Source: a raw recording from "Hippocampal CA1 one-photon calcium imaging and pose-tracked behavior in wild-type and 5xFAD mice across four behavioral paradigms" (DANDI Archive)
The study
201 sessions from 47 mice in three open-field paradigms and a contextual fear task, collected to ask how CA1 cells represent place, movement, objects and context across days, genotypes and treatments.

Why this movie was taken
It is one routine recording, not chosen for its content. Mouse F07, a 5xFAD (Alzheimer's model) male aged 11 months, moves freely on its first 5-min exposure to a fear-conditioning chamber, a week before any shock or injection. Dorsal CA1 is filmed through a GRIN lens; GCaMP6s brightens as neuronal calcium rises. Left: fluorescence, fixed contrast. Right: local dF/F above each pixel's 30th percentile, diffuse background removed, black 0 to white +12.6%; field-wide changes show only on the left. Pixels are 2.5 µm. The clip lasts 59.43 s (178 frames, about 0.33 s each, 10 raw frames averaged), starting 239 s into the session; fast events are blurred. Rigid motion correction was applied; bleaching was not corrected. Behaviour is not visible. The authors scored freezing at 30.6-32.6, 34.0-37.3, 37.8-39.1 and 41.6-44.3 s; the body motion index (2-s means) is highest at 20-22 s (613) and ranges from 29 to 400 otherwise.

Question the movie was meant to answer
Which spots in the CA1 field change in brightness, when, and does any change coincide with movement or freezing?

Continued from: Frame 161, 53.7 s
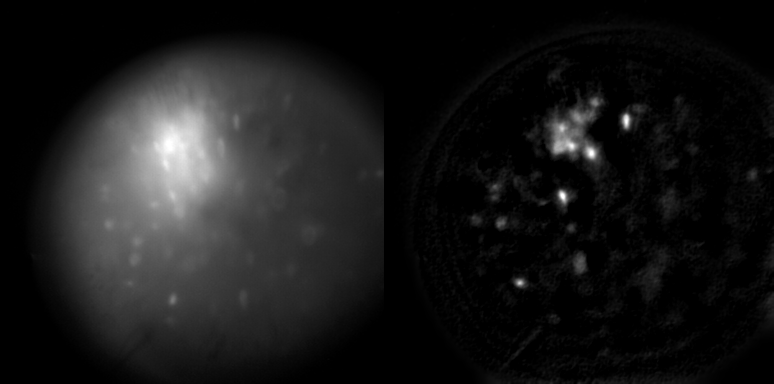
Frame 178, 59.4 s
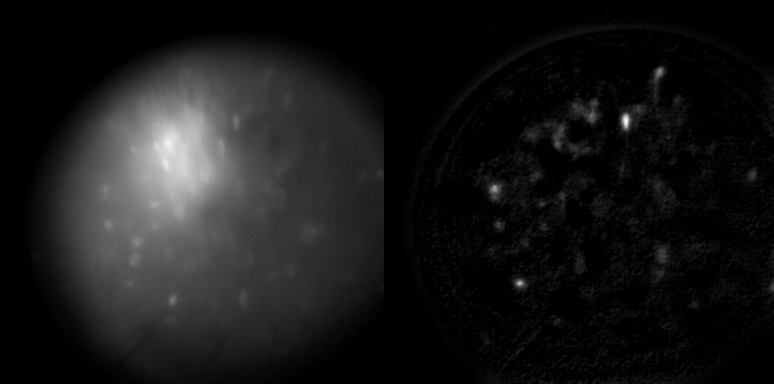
The core's surge runs out over several seconds while brief bursts pass through separate neurons. The compact source at the core's lower right is strong until 54.7 s, then a broad, lumpy signal brightens beside it by 55.7 s and declines to a dim, broken ring by 59.4 s, probably as calcium clears in several cells and out-of-focus light fades. Movement is fairly strong at 54-56 s, yet fluorescence across the whole field does not rise with it, unlike at 20-22 and 28-30 s.

The patch's lower-edge neuron drops sharply by 54.4 s, with a small bump at 55.1 s. After sinking by 57 s it brightens weakly again near 57.8 s, so it probably fires a little more rather than merely decaying. A cell just below it flares at 54.1 s, and another to its left at 55.4 s; each fades within about 1-2 s, suggesting short bursts.

The cell above the right flank weakens until 57.1 s, then recovers steadily to the end, probably with renewed firing, and the lower-left cell stays bright. By 59.4 s a new source near the upper right edge lights up with a thin tail, perhaps a dendrite. No freezing was scored, so CA1 activity here keeps turning over without it.

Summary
Dorsal CA1 neurons fire in bursts, calcium enters during spiking, and GCaMP6s reports each burst as a fast rise and slower fall. Only a small, changing subset is active at any moment. The upper-left cell stayed bright until about 26 s, then faded over the next 10 s. The lower cell was bright at the start, weak from about 14 to 20 s, bright again to about 36 s and then faded. Others flared briefly, often more than once: the lower-left neuron at 6.4, 28.2 and 41.3 s, the flank cell at 22.8, 25.9, 31.2 and 33.9 s, and the patch's lower-edge neuron at 40.0, 47.3 and 53.1 s, with a smaller event at that place at 17.8 s.

The hazy patch contains active sources. It surged near 14.8, 20.5, 30.9, 34.2, 42.3 and 53.7 s, often passing between neighbours. Late in the movie a cell above the right flank became steadily bright. By 59.4 s the strongest sources differed almost entirely from those at the start. Separately, fluorescence across the whole field fell about 18% from 13.4 to 17.5 s, while the border was displaced by about 5 µm, and peaked at 21.2 s. Opposite changes in different cells, and the upper-left cell's steady contrast through that swing, argue against bleaching, illumination or uniform refocusing as the sole cause.

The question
The movie answers this partly. It shows clearly which sources change and when: compare 0.0, 19.5, 29.2, 40.0 and 59.4 s. The clearest overlap with movement is field-wide, not cellular: diffuse fluorescence was highest (21.2 s) inside the 20-22 s movement peak and rose again during strong movement at 28-30 s, falling 8% as the first freezing bout began. But its recovery began near 18 s, it did not rise with movement at 54-56 s, and over the clip it barely tracked the motion index (r about 0.15 in 2-s bins, trend removed). It did follow speed in one minute of this mouse's open-field session (r about 0.8), but in four other mice, two 5xFAD and two wild-type, r ranged from -0.5 to 0.6. Neuropil, out-of-focus cells, blood flow and brain motion remain possible sources.

Patch surges overlapped the starts of two freezing bouts (30.6-30.9 and 33.6-34.2 s), the first building from about 29.5 s. The third and fourth bouts brought opposite changes in different cells, and comparable surges at 14.8, 20.5 and 53.7 s occurred without freezing. These overlaps do not establish a behavioural link. One minute, four bouts, one movement peak and possible brain motion are too little to test one.

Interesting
1. Several neurons fired repeatedly at unchanged positions; the lower-edge neuron burst at 40.0, 47.3 and 53.1 s, 6-7 s apart, with a tail that was clear in the first two. Such cells may have re-entered a preferred location or state, or be abnormally excitable, as reported for CA1 cells in 5xFAD slices [PMC8204558] and, during running but not quiet wakefulness, in APP/PS1 mice [PMC9723144]. Recurrence: fairly sure; cause: unknown. Test these events against position over the full session and in wild-type mice.

2. Neighbouring sources in the patch became active in turn (3.0-5.0 s, 14.1-14.8 s). This could reflect shared input or local interactions, but overlapping cells are an alternative, and the second run began just as the field border shifted. Confidence: low to moderate for the first, low for the second. Separate the sources computationally, compare their order with shuffled data, and repeat with two-photon imaging.

3. The upper-left cell held a steady contrast for about 25 s, then lost about 60% of it in raw fluorescence by 38 s, across both movement and freezing. Its firing may have slowed, or it may have drifted out of focus. Dimming: sure; cause: uncertain. Check whether it recovers across the session, using z-resolved imaging or a calcium-independent reference label.

